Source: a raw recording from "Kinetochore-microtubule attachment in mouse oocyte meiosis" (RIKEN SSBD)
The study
The authors ask how the stability of attachments between kinetochores and spindle microtubules is regulated in meiosis I of mouse oocytes, and how this relates to the stretching of bivalents (paired homologous chromosomes), Aurora B/C kinase and phosphatase at kinetochores.

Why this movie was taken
It is one of several recordings of oocytes with two kinetochore layers labelled, some slow over the first 5 h of meiosis I and some, like this one, fast at about 5-6 h. The exact stage at the first frame is not recorded. No drug or other treatment is stated; "Nuf" in the file name is not explained. Left: fluorescence, Hec1-mEGFP (outer kinetochore, green) and tdTomato-CENP-C (inner kinetochore, magenta), a confocal maximum projection of 35 planes 0.5 µm apart, so separation in depth is lost. Right: transmitted light, middle plane only. 32 frames about 1 min apart, 0 to 30.87 min; field 27 µm, 0.060 µm per pixel. One frame is missing and black. Images are smoothed, contrast is fixed for this movie, and bleaching is uncorrected. Jumps of the whole field are probably microscope re-centring.

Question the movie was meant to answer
How are the inner and outer kinetochore markers positioned relative to each other, and how do kinetochores move, over about half an hour at this stage?

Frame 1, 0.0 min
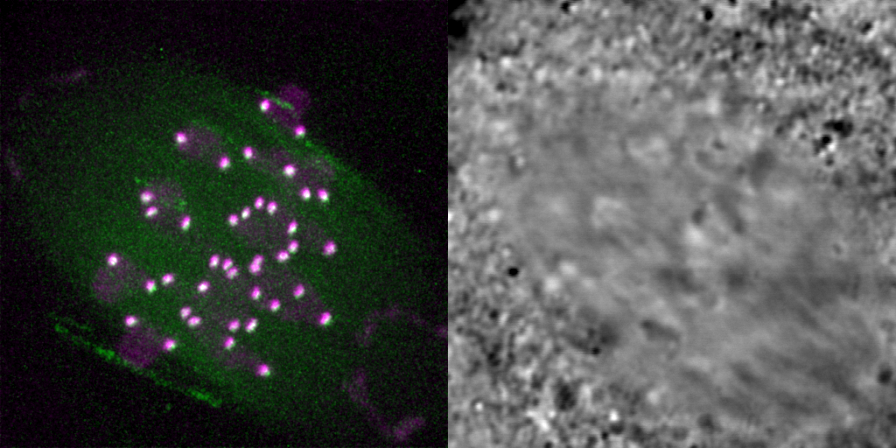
This is the meiosis I spindle of a mouse oocyte, built without centriolar centrosomes. It normally holds 20 bivalents, each two homologs linked by crossovers and cohesion, with the paired sister kinetochores of each homolog acting largely as one unit. About 40 kinetochore spots are resolved here, as expected if each sister pair makes one spot. CENP-C marks the chromatin-side kinetochore base, and Hec1 marks the outer layer, where the Ndc80 complex grips microtubules. In other studies, Aurora B/C phosphorylates Hec1 and weakens that grip [PMC10598138], while kinetochore phosphatase favours stable attachment. Pulling homologs toward opposite poles stretches the bivalent. The recording asks how the two layers sit and how kinetochores move under that tension.

The spindle is already bipolar: Hec1 fills an elongated body, the matching transmitted-light zone excludes granules, and faint striations, probably microtubule bundles, run along its long axis. Hec1 also lines straight fibres at the spindle's flanks. Several peripheral bivalents look bioriented and stretched, with two kinetochores about 2.6–3 µm apart along the spindle axis and faint CENP-C haze over the chromatin between them. The bivalents form a broad belt, about 15 µm between the outermost pairs, and central ones overlap too much in projection to pair confidently. Homologs have not segregated, so this is probably late prometaphase or metaphase I. The two markers largely coincide at each spot; attachment stability cannot be judged from one frame. Fainter CENP-C-channel material forms an open arc at one broad pole, where acentriolar organizing centres would sit, though nothing here identifies it.

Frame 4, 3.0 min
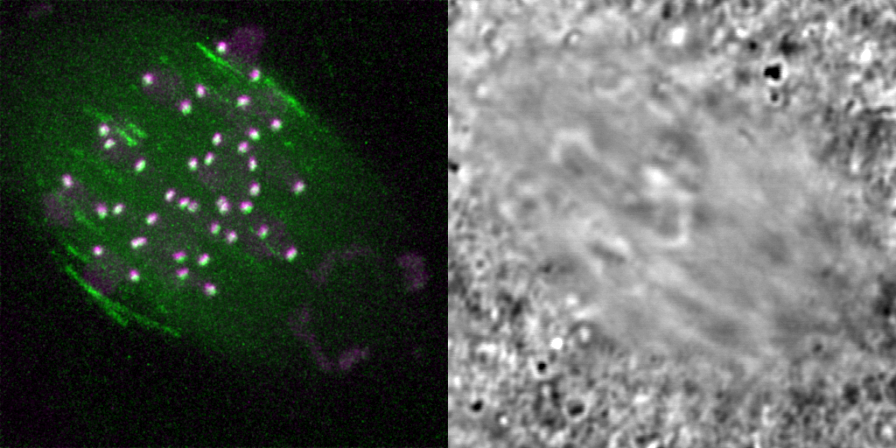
Microtubule bundles carrying Hec1 have become more prominent, while the bivalents keep their bipolar, stretched arrangement. The flank fibres brighten over successive minutes, and short parallel Hec1 streaks appear beside bivalents near one flank, first at 1 min and more clearly by 2–3 min. Ndc80 complex not held at kinetochores can bind microtubule lattices, so tagged Hec1 is probably gathering on existing bundles. More bundling, or a focus shift bringing surface fibres into the projected stack, could also contribute.

The clearest peripheral pairs keep their kinetochores about 2.6–3 µm apart along the spindle axis, so pulling and homolog linkage appear roughly balanced. Central kinetochores shift slightly relative to their neighbours, but no homologs separate. The spindle and nearby cytoplasmic granules move together, so the larger displacement is not chromosome transport. Hec1 and CENP-C show small offsets, often in the same direction on both kinetochores of a pair; channel misalignment could therefore account for part of them.

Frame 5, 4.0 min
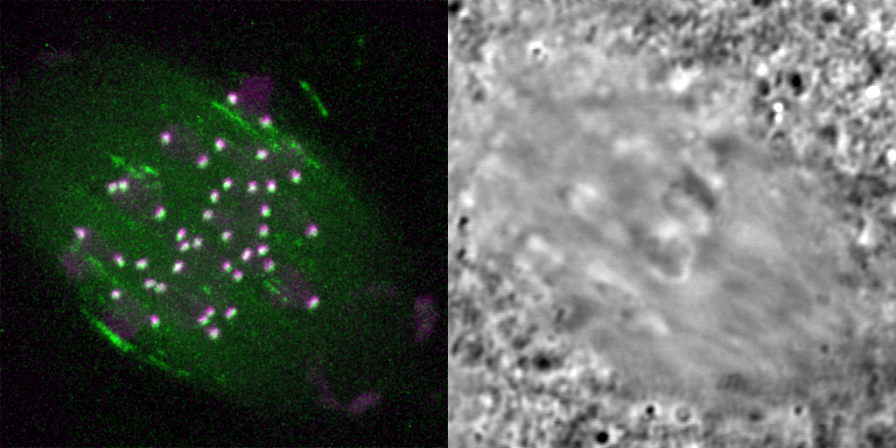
The spindle still holds its bivalents under bipolar pull while the Hec1-decorated bundles around them rearrange. A straight Hec1 rod about 2.5 µm long now lies in the cytoplasm just outside one flank, close to parallel with the spindle's long axis. It is probably Hec1 on a microtubule bundle or another elongated Hec1 assembly, but I cannot tell whether it formed there, left the flank or entered the imaged depth. The nearby flank fibre is dimmer along part of its length, and the short streaks near the opposite flank have changed pattern. The earlier brightening was therefore not a uniform, steady gain of Hec1; turnover or a focus change fits better.

The outermost pair at one flank goes from about 2.6 to 2.4 µm while the pair at the opposite flank goes from about 2.6 to 2.8 µm. Such opposite, small changes point to tilt of single bivalents, fluctuating tension or measurement scatter, not a spindle-wide loss of pull. Two close kinetochores at one end of a peripheral bivalent have changed their relative orientation, suggesting local rotation, though they may belong to different chromosomes. Most kinetochores shift together, and no homologs separate.

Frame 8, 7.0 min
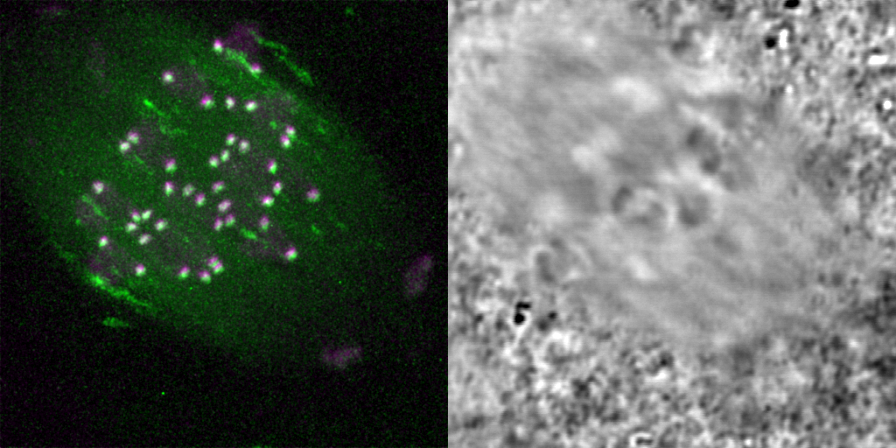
Individual bivalents are adjusting position along the spindle while staying stretched. The bivalent nearest one pole at one edge of the belt moved about 2 µm inward relative to a flank neighbour, mostly by 5 min, then largely held its place. Its chromatin haze moved with it, fitting late alignment or oscillation of a still-linked bivalent, as attached microtubules grow and shrink or motors push the arms. Its inner partner lies in a tightening kinetochore cluster, so that pairing is tentative; tilt in depth could add to the apparent shift.

The clear flank pairs still span about 2.7–2.8 µm, so the small narrowing at 4 min did not continue. No homologs separate.

Outside the spindle, the Hec1 rod is now a longer, slightly wavy fibre, nearly 4 µm, lying closer to the flank, and a short one appears beyond the opposite flank. Hec1-coated microtubule bundles extending, joining or entering the imaged depth could all explain this.

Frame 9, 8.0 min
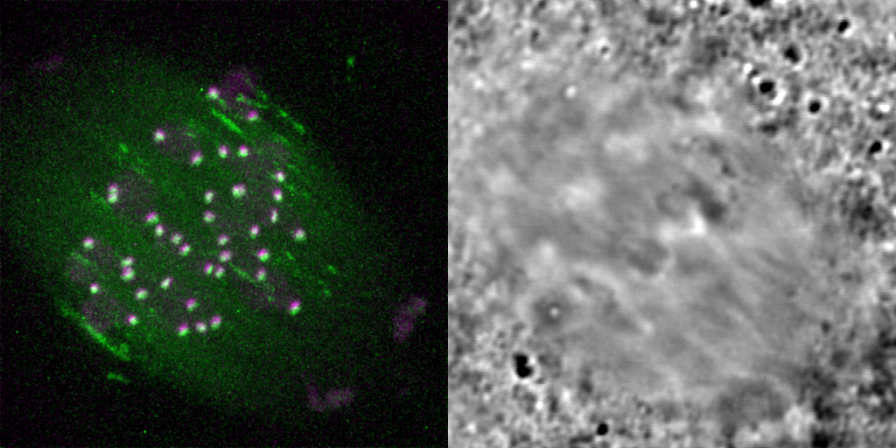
The bivalents stay under bipolar pull while kinetochores within the belt rearrange. After allowing for the roughly 3 µm shift shared with cytoplasmic granules, a crowded group of kinetochores toward one flank has opened out, and another close pair elsewhere has changed orientation. These changes probably combine local bivalent movement and tilting with some roll of the spindle. Roll would make kinetochores at different depths slide past one another in projection, so individual speeds and new pairings are uncertain. The changed transmitted-light plane supports a shift in depth, but does not prove roll.

The clear outer-flank bivalent still spans about 2.7 µm, while its neighbour goes from roughly 2.9 to 2.6 µm, a change that tilt alone could produce. No homologs separate.

Hec1-coated fibres along both flanks look straighter, and the fibre on one flank now spans nearly 5 µm. Bundles may be joining or extending, though spindle reorientation could expose more of their length.

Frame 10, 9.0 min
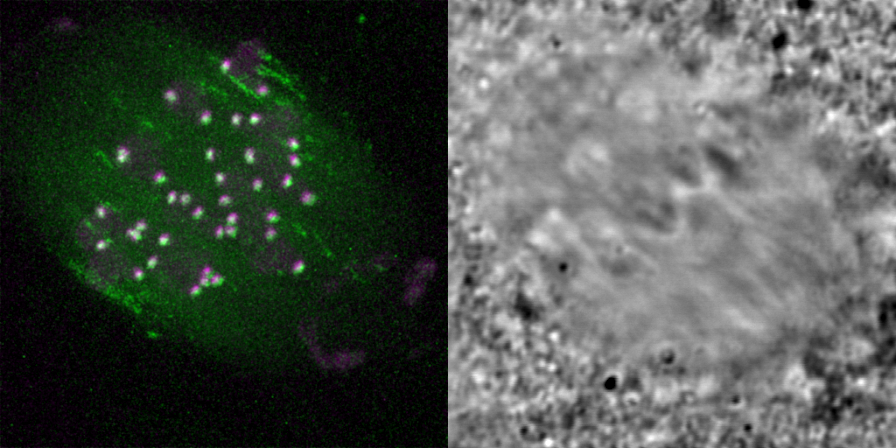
The bivalents remain linked and under bipolar pull while their kinetochores crowd together on one side of the belt. Most of the roughly 2.3 µm displacement is shared with cytoplasmic bodies, so it is not chromosome transport. After allowing for it, four kinetochores near one flank close into a tight cluster, and two neighbouring pole-facing kinetochores go from about 2.8 to 1.9 µm apart. At the opposite flank, the outermost bivalent shifts slightly inward as a unit. Crowding at both edges fits continued spindle roll, though local bivalent movement could contribute.

The clear outer pairs still span about 2.5–2.8 µm along the axis, giving no sign of lost tension or segregation. An elongated body in transmitted light, probably bivalent chromatin, lies between two kinetochores about 2.7 µm apart, supporting that pairing in the central belt.

At the broad pole, faint CENP-C-channel material again joins the brighter patches into the open arc seen in the first minutes, which was not visible a minute ago. The patches keep their place relative to the belt, so a shift in imaged depth is the simplest reason. Hec1-coated fibres look more broken along one flank and more closely grouped along the other, again consistent with a changed view or bundle turnover.

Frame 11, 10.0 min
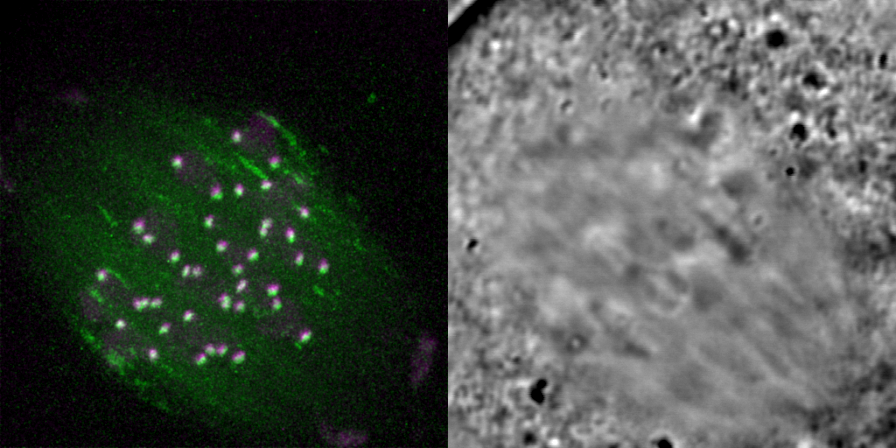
The linked bivalents shift around one another again, and the crowding seen a minute earlier loosens. The four-kinetochore cluster near one flank opens from about 1.4 to 2.2 µm across, and the two neighbouring pole-facing kinetochores go from about 1.9 to 3.1 µm apart. One kinetochore spot toward a pole resolves into two about 0.9 µm apart; probably two overlapping kinetochores slid apart, rather than one splitting. So rapid a reversal fits spindle rocking or bivalents jostling locally better than lasting compaction of the belt. The roughly 4.3 µm bulk displacement is shared with cytoplasmic bodies.

Tension seems maintained: the outermost flank bivalent still spans about 2.7 µm and its neighbour returns to about 2.9 µm. In the central belt, the elongated chromatin body still lies between kinetochores about 2.8 µm apart and moves with them, strengthening that pairing. No homologs separate.

Hec1-coated fibres persist along both flanks but are rearranged, with a short streak near the pole-side belt edge more distinct.

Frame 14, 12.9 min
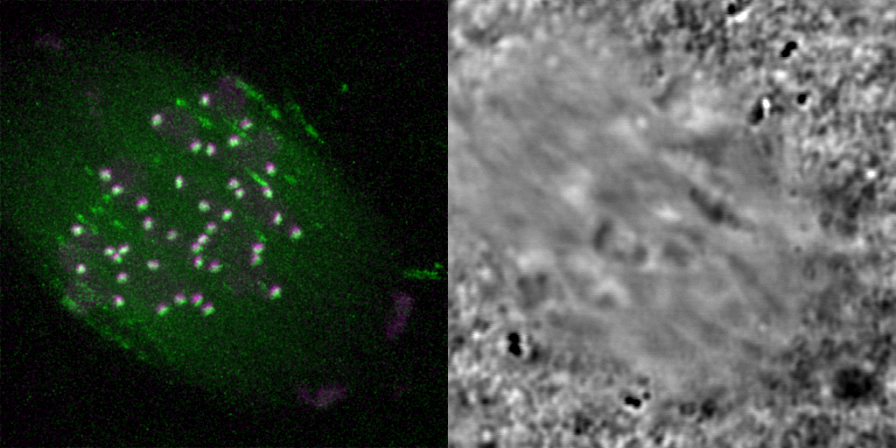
The bivalents stay bioriented and linked while the belt they form has become narrower. Both clear outer-flank pairs still span about 2.8–3.0 µm, and the central pair flanking the visible chromatin body holds about 2.7 µm, so tension appears sustained and no homologs separate. The outermost bivalents of the two flanks now lie about 12.8 µm apart, down from about 15 µm at the start and 13.4 µm at 10 min. The Hec1-filled body is no narrower, still about 17.7 µm across at the belt. Roll of the spindle, which carries edge bivalents toward the middle of the projection, could do this, as could bivalents moving inward across the spindle.

Local rearrangement continues. Two central kinetochores, about 0.5 µm apart until 11.9 min, are probably the ones now 1.6 µm apart. As this is less than a stretched pair's span, they may belong to different bivalents sliding past each other.

Hec1 streaks inside one flank are most prominent at 11–12 min, then shorten or fragment, while short streaks appear among bivalents near the opposite flank. A new streak lies well outside the spindle, oblique to its axis. It is probably Hec1 on a cytoplasmic microtubule bundle, or a Hec1 assembly, that formed or drifted into the imaged volume. Hec1 outside kinetochores is therefore not confined to spindle-aligned fibres.

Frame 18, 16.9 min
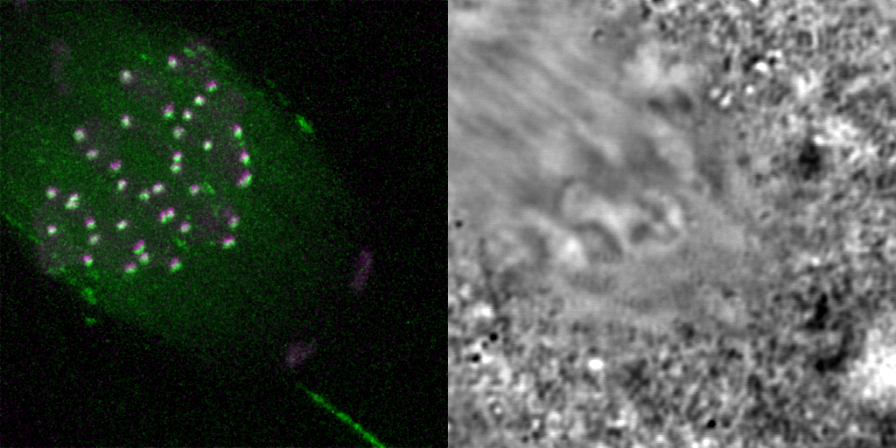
The bivalents remain linked and under bipolar pull, while a kinetochore jutting toward one pole draws back into the belt. Relative to the outermost bivalents of both flanks, it moves about 1 µm inward along the spindle axis, nearly all of it between 12.9 and 13.9 min, and then stays in. A neighbour moves in, out and in again by about 1 µm, fitting oscillation as attached microtubules grow and shrink, or spindle rocking. That edge is now more even, but local alignment and roll cannot be separated. The Hec1-filled body is also slimmer at the belt, about 16.4 µm across against 17.7 µm at 12.9 min, through real narrowing of the spindle or a shallower slice of it being imaged.

The outermost bivalent spans about 2.8 µm and its neighbour about 3.3 µm, up from 2.9; one frame cannot distinguish extra stretch from tilt. No homologs separate.

Hec1 streaks among the bivalents fade after 13.9 min, one flank fibre shortens, and the oblique cytoplasmic streak is gone by then. At 16.9 min a straight Hec1 fibre over 6 µm long appears beyond one pole and runs out of the field. The bivalent outlines in transmitted light differ too, so it may have entered the imaged depth, but growth within a minute is also possible.

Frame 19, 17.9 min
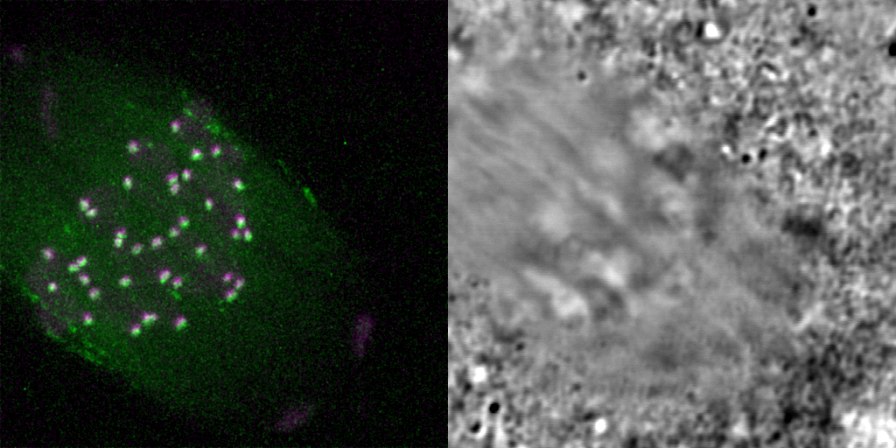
The bivalents keep their bipolar stretch while neighbouring kinetochores slide past each other. The outermost flank bivalent still spans about 2.8 µm, and its neighbour eases from about 3.3 to 3.1 µm. The earlier widening has therefore not grown into homolog separation, and tilt or fluctuating tension remains enough to explain it.

After allowing for the roughly 3.8 µm shift shared with cytoplasmic bodies, two kinetochores on one side of the belt close from about 1.4 to 0.6 µm, while crowded spots on the opposite, pole-facing side resolve into groups of three. Opposite changes across the belt, with bivalent outlines blurring in transmitted light, fit tilt or roll plus local jostling better than a coordinated chromosome movement.

The long Hec1 fibre beyond the pole is no longer seen, but the same shift would carry it out of the field, so this is not evidence of disassembly. Hec1 now forms more beaded lines along both flanks, probably on surface microtubule bundles that are rearranging or newly exposed.

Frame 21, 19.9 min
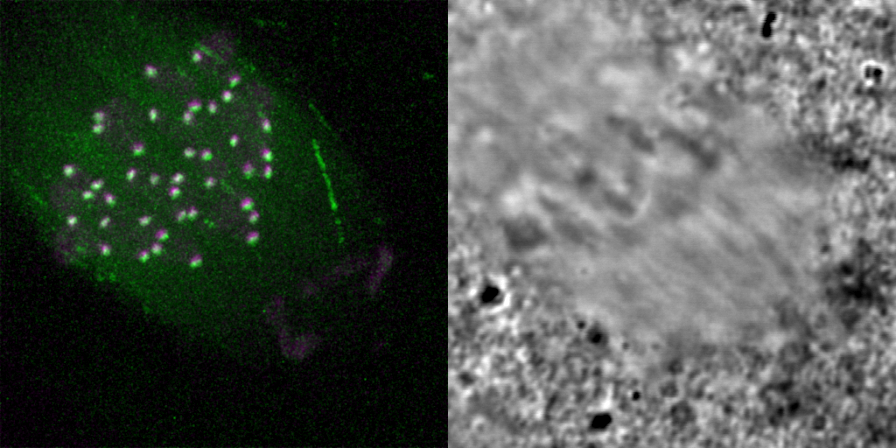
The bivalents stay linked and stretched while the polar material of the spindle changes in view. The patches of signal in the tdTomato-CENP-C channel that flanked the broad pole at 17.9 min are, by 19.9 min, joined by fainter material into an open arc about 7–8 µm across, like that seen at 0–3 and 9 min. At the same time an elongated patch beside the opposite pole, clear at 16.9–18.9 min, disappears although it would still lie in the field. One pole's material coming in as the other's goes out fits a shift in imaged depth across an inclined spindle; tilt could do the same, but the pole-to-belt distance barely changes. The patches move with the spindle, so this is probably polar material. In other studies, acentriolar microtubule-organizing centres gather at such poles, but no MTOC marker is imaged here, and CENP-C binding, bleed-through or autofluorescence remain possible.

The outermost bivalents at both flanks still span about 2.6–2.7 µm, with no homolog separation. Three pole-facing kinetochores spread from about 1.1 to 2.1 µm, fitting local sliding or a changed view.

A Hec1-coated fibre about 6 µm long appears beside the flank between 18.9 and 19.9 min, alongside the older, fainter streak. Entry into the imaged depth or microtubule growth could each explain it.

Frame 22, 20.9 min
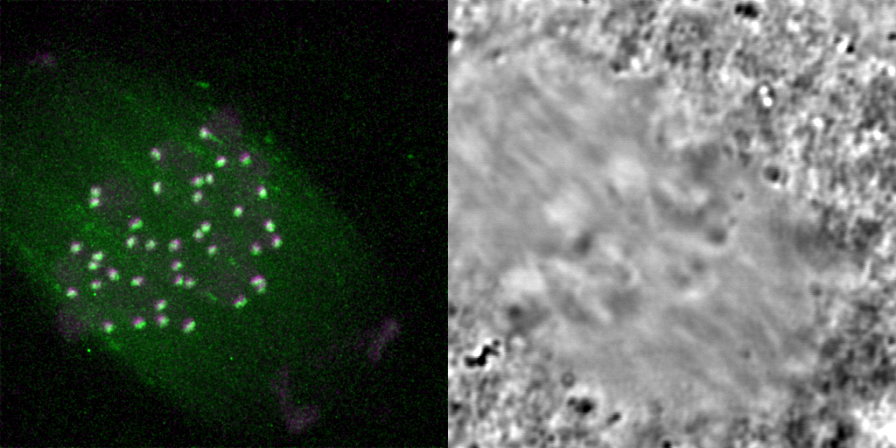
The Hec1-coated cytoplasmic fibre is short-lived in view, while the spindle keeps its bivalents stretched. The fibre, about 6 µm long beside the flank at 19.9 min, is gone a minute later with its fainter neighbour, although the roughly 4.3 µm shift shared with granules would have left both in the field. Disassembly, Hec1 release or exit from the imaged depth could each explain this; the changed transmitted-light plane keeps depth open.

The outermost flank bivalents span about 2.9–3.0 µm, up from 2.7, too small a change to separate tension from tilt, and no homologs segregate. After allowing for the shift, one pole-facing kinetochore draws inward by about 1.2 µm while its two neighbours nearly overlap, again fitting oscillation or local sliding.

The material joining the polar patches fades, but the patches persist. The shift also brings back into the field a small CENP-C-channel patch near the tip of the opposite pole, seen repeatedly since the start, so such material lies at both poles, though its identity remains untested.

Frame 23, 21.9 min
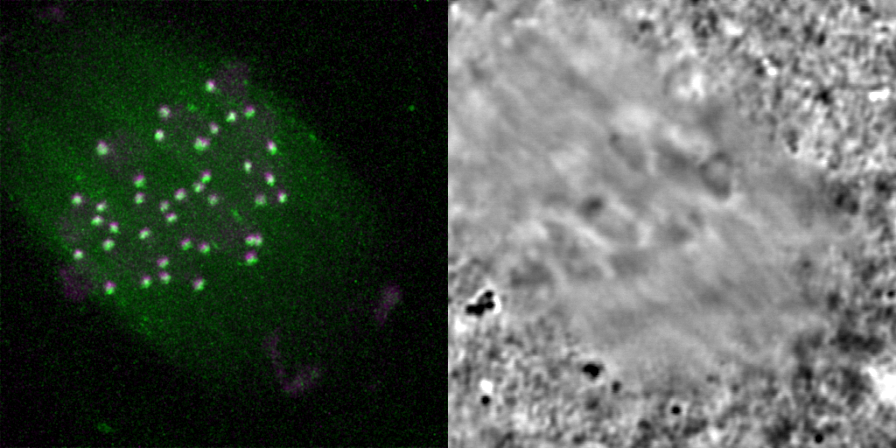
The bivalents remain linked under bipolar pull while kinetochores slide past one another over distances well below a bivalent's span. The outermost pairs span about 2.8 µm at one flank and 2.7 µm at the other, so the slight widening at 20.9 min has already gone and no homologs separate.

After allowing for the roughly 2.6 µm shift of the whole spindle, which most nearby granules broadly share, two pole-facing kinetochores 0.7 µm apart now overlap. Elsewhere a close pair opens from about 0.5 to 1.2 µm, and one crowded spot resolves into two. Closing and opening together fit small local movements plus tilt better than coordinated transport. A rounded body, probably bivalent chromatin, sharpens in transmitted light between one flank pair, supporting that pairing and a slight depth change.

Hec1 streaks along that flank fade, but a short one persists among the bivalents, so bundle turnover or depth remains possible. The CENP-C-channel patches persist near both poles.

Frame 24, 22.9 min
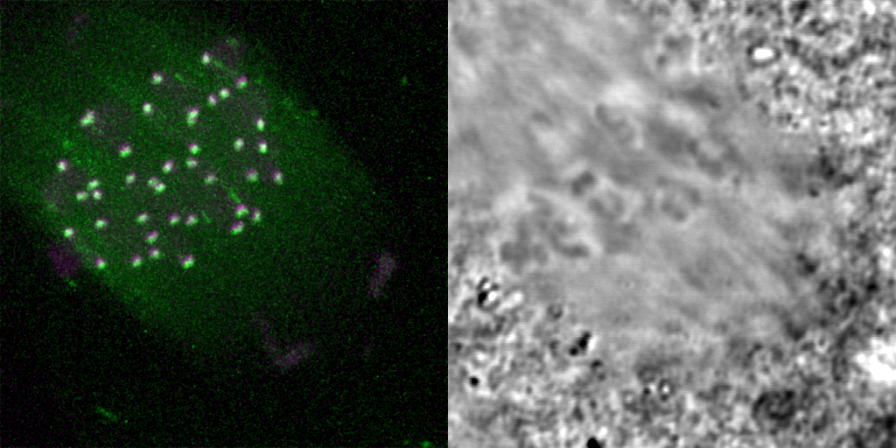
Hec1-bearing bundles are now clearest running between and beside the bivalents, which stay linked and under bipolar pull. The short streak seen among them at 21.9 min lengthens from about 0.8 to 1.7 µm, between two kinetochores about 2.6 µm apart with a chromatin-like body between them in transmitted light. Another thin line spans the two kinetochores of an outer-flank bivalent. These could be interpolar bundles passing alongside bivalents, as bridging fibres do in somatic spindles, but projection could merely superimpose them. Growth, more Hec1 binding or a depth change remain possible.

The outermost pairs span about 2.6 µm, within earlier fluctuations, and no homologs separate. The outermost bivalents of the two flanks have moved apart again, to about 13.5 µm from about 12.4 µm at 18.9 min, while the Hec1 body stays about 16 µm wide; roll or rearrangement of the belt inside the spindle fits this better than widening of the spindle. After allowing for the roughly 1.7 µm shift shared with granules and polar patches, two close kinetochores open from about 0.5 to 1.0 µm and two neighbours from about 1.3 to 2.1 µm, again fitting local sliding or tilt. Striations toward one pole sharpen, probably microtubule bundles coming into focus.

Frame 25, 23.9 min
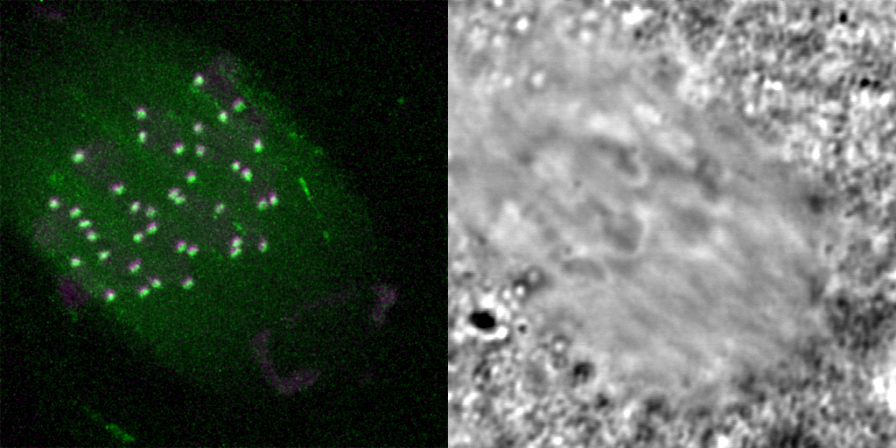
The bivalents stay stretched as the broad pole's material comes back into view, probably because the imaged depth has shifted again. Faint CENP-C-channel material once more joins the polar patches into an open arc about 7–8 µm across, while the patch beside the opposite pole at 22.9 min disappears although it should still lie in the field. This exchange between poles has now recurred, favouring persistent material at both ends that enters and leaves the imaged volume, although spindle tilt could contribute.

The outermost pairs span about 2.7–2.9 µm and no homologs separate. After allowing for the shared shift of roughly 1.7 µm, two neighbouring kinetochore groups near one flank appear to close from about 1.5 to 0.7–0.8 µm, while two other neighbours open from about 1.0 to 1.6 µm. These opposing changes fit roll plus local sliding.

Hec1 streaks among the bivalents have largely faded, so a lasting bridging-fibre arrangement is not supported. A broken Hec1 fibre about 4 µm long now lies along one flank, and a cytoplasmic streak beyond the opposite flank lengthens, through bundle turnover or a depth change. Striations toward the broad pole also spread in transmitted light.

